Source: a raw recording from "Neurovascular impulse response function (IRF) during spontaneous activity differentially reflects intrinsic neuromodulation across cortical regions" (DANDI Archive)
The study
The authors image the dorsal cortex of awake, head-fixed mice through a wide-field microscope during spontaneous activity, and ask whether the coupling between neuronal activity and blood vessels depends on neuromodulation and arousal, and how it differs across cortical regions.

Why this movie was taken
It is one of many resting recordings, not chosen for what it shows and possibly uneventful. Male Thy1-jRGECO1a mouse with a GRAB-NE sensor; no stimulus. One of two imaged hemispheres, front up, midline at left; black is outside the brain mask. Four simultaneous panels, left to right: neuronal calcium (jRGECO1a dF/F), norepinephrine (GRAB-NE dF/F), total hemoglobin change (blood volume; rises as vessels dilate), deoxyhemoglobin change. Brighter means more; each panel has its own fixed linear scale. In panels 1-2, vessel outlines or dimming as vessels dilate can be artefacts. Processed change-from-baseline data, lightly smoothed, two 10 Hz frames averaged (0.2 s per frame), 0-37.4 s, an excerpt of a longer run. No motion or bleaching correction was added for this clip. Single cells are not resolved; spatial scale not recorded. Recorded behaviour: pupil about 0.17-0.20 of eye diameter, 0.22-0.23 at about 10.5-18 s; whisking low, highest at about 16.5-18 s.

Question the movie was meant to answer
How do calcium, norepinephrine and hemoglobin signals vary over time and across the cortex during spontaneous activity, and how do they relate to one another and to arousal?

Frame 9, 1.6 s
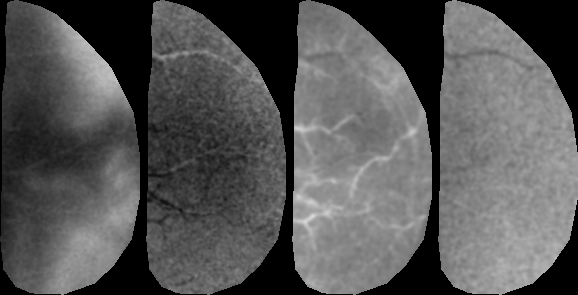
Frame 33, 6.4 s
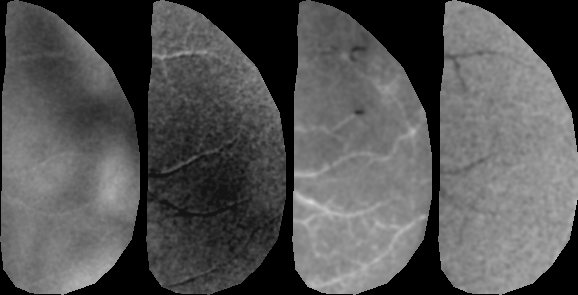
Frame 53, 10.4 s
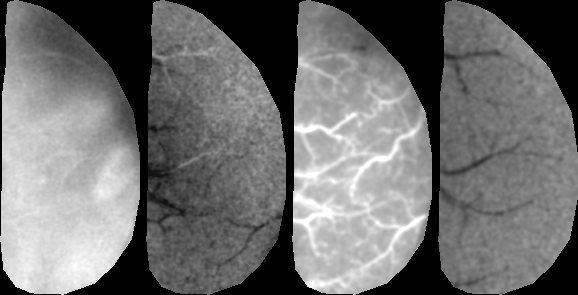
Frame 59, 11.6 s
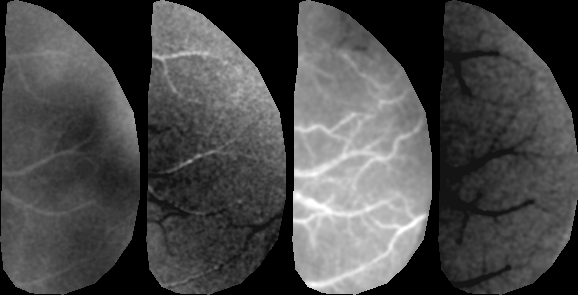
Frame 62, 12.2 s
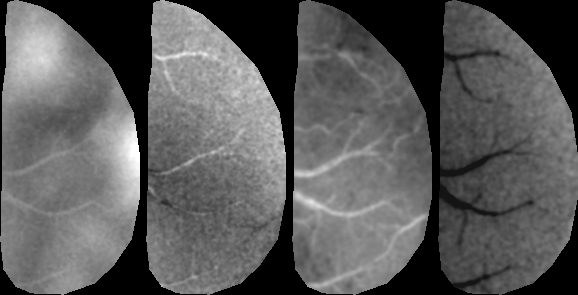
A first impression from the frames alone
An artery may change calibre from its downstream end first, both when it fills and when it empties. At 1.0 s the distal segment of this artery already stands out faintly while its lateral trunk does not; by 1.6 s the whole artery is filled. During emptying the distal part also leads: at 4.2-5.2 s it has faded while the lateral trunk is still visible. At 28.8 s a small dark stub sits at about the artery's downstream end, and by 29.8 s a longer length is dark. At 35.2 s a dark stub returns at nearly the same place while the trunk just upstream is still bright. From other work, dilation can start near active tissue and be conducted upstream along the endothelium to pial arteries. A downstream-first order for constriction as well as dilation would be less expected, and the notes do not describe it. Alternatives: the trunk and tip lie in territories with different neuronal drive (likely at 27-29 s, when anterior cortex was filled and posterior cortex was not), thicker trunks give more signal, or the stub is another vessel or slight movement.

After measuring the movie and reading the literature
Brain artery's far end fills slightly first
In one resting mouse, the far end of a surface brain artery changed about 0.2 s before its trunk in two of three recordings, mostly while filling, and the dark stub near its tip turned out to be a separate short segment that shifts along a thin bridge.

The first reader saw a lateral artery whose downstream half seemed to fill and to empty before its trunk, with a dark stub near its tip. Three tests matter: onset order over all cycles, whether calcium explains it, and whether the stub belongs to the artery.

Against the claim first. Emptying is distal first in only 11 of 20 cycles over three movies of one mouse, with 8 opposite. Fillings are 11 of 19, and the third movie goes mostly the other way. Without tissue subtraction there is no lead. A test meant to support upstream conduction failed: the trunk's match to distal calcium is not better than shifted data (p 0.23, 0.15), and posterior calcium matches it as well.

What stands: at the cited frames the distal half is ahead in filling (0.47 vs 0.31 of range at 1.0 s) and in some emptyings (0.33 vs 0.43 at 5.2 s). Over the main clip its contrast leads by 0.24 s (interval 0.06-0.44), growing with distance and insensitive to background choice; a second movie gives 0.22 s, a third 0.09 s with an interval including zero. So 2 of 3 movies, one artery, one mouse. This fits known retrograde dilation (PMC7481125), but a slower, thicker trunk fits too, since a neighbouring lateral artery shows the same lead. Cause is untested.

The stub is real but misassigned. It lies beyond the filling part of the artery, in a thin bridge towards a midline artery. An automatic census found seven dark episodes: four of four in two movies shift towards the artery tip, three of three in the third drift away, two of them loosely. Tight ordering occurred in 5 of 7 bridge episodes and 4 of 39 control episodes, with a cut-off set afterwards. Collaterals are reported to carry near-zero, slowly oscillating flow (PMC6695737), which such a segment could reveal; travelling constriction, or staggered darkening of fixed pieces, fits as well.

Could processing have done it? The clip averages two 10 Hz frames, so the lag is about one displayed frame and could be finer or coarser than shown. Smoothing of 1.5 px blurs narrow vessels but does not shift time. Values are changes from baseline, so 'dark' means below that baseline, not empty. The wide-field view adds depth and tissue signal, which is why the sign depends on subtraction. The clip is 37 s from one run, so few cycles are available. Motion is unlikely to make the stub in the main clip, but was not measurable in the second movie.

Verdict: filling order, a modest spontaneous case of a known effect; emptying order, not supported; stub, real and worth a direct test. The source paper was not found; its record is silent.

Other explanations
A) Thicker trunk responds more slowly in both phases, without travel. About 0.3. For: posterior lateral artery -0.27, -0.10, -0.21 s; two shorter midline arteries -0.08 to +0.05 s. Against: nothing decisive; calibre not measurable here.

B) Regional drive differing between the two ends. About 0.2. For: 27.2 s, trunk 0.58 vs distal 0.25; split fillings in rec_16123979; posterior calcium tracks the trunk well. Against: local calcium predicts the wrong lag sign in two movies.

C) Subtraction or a crossing vein. About 0.1. For: raw signal has no lead. Against: five background choices agree, -0.19 to -0.28 s in the two movies.

D) Tissue motion makes the stub. <0.1. Against: in the main clip a nearby vein centroid wanders within about 2-3 px with no steady matching shift, while the stub moves about 8-10 px. In rec_16123980 the vein centroid was unmeasurable, and NE-panel registration failed in several frames.

E) Stub as travelling local constriction versus hemoglobin-poor slug: about even. The dip (about -1.3 uM over 10 px) is no deeper than the trunk reaches, so narrowing suffices.

F) Apparent sliding from staggered darkening of fixed vessel pieces. About 0.3. For: 4 of 39 control episodes also give |r| at least 0.84.

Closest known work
NEAREST: PMC7481125, opened in passages. Awake mice, stimulus-evoked total hemoglobin rise travels retrogradely from arteriole to upstream pial artery, about 1.6 mm/s, 0.25 s sampling. Same signal, direction, timescale. Left as new: only that a similar order appears in spontaneous fluctuations in one artery.

PMC12337775, opened in passages: endothelial gap junctions carry dilation along arteries at about 4 mm/s. Same candidate mechanism; differs in two-photon/optogenetic method; no along-vessel order for constriction in the passages read.

PMC6286957, opened in passages: cites Chen 2014 for distal-to-proximal pial dilation.

PMC6695737, opened in passages: collaterals at baseline have near-zero flow oscillating to-and-fro about 1-10 times a minute. Nearest to the stub; left as new: a moving dark hemoglobin segment, not mentioned in the passages read.

PMC10621965, opened in passages: simulated low residual collateral flow.

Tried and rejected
Raw on-vessel lag: no distal lead. Automatic half-level crossings: several multi-peak windows gave 2-6 s values, so only the sign counts were used. 'Trunk follows distal calcium' as support for conduction: withdrawn as non-specific and not significant. 'One direction every time' for the stub: withdrawn, third movie opposite. Order-permutation p for single slides: ignores autocorrelation, replaced by the census and control windows. Stub darker than any trunk: rejected for the posterior bridge. Deoxyhemoglobin at the stub: raised early in the 34 s episode (+5 to +9 grey, clip sd 3.5), not in the other two, inconclusive. Other mice's dip maps: dips on other structures, not attributable. Not possible here: diameter, flow or hematocrit, 10 Hz raw frames, raw motion.

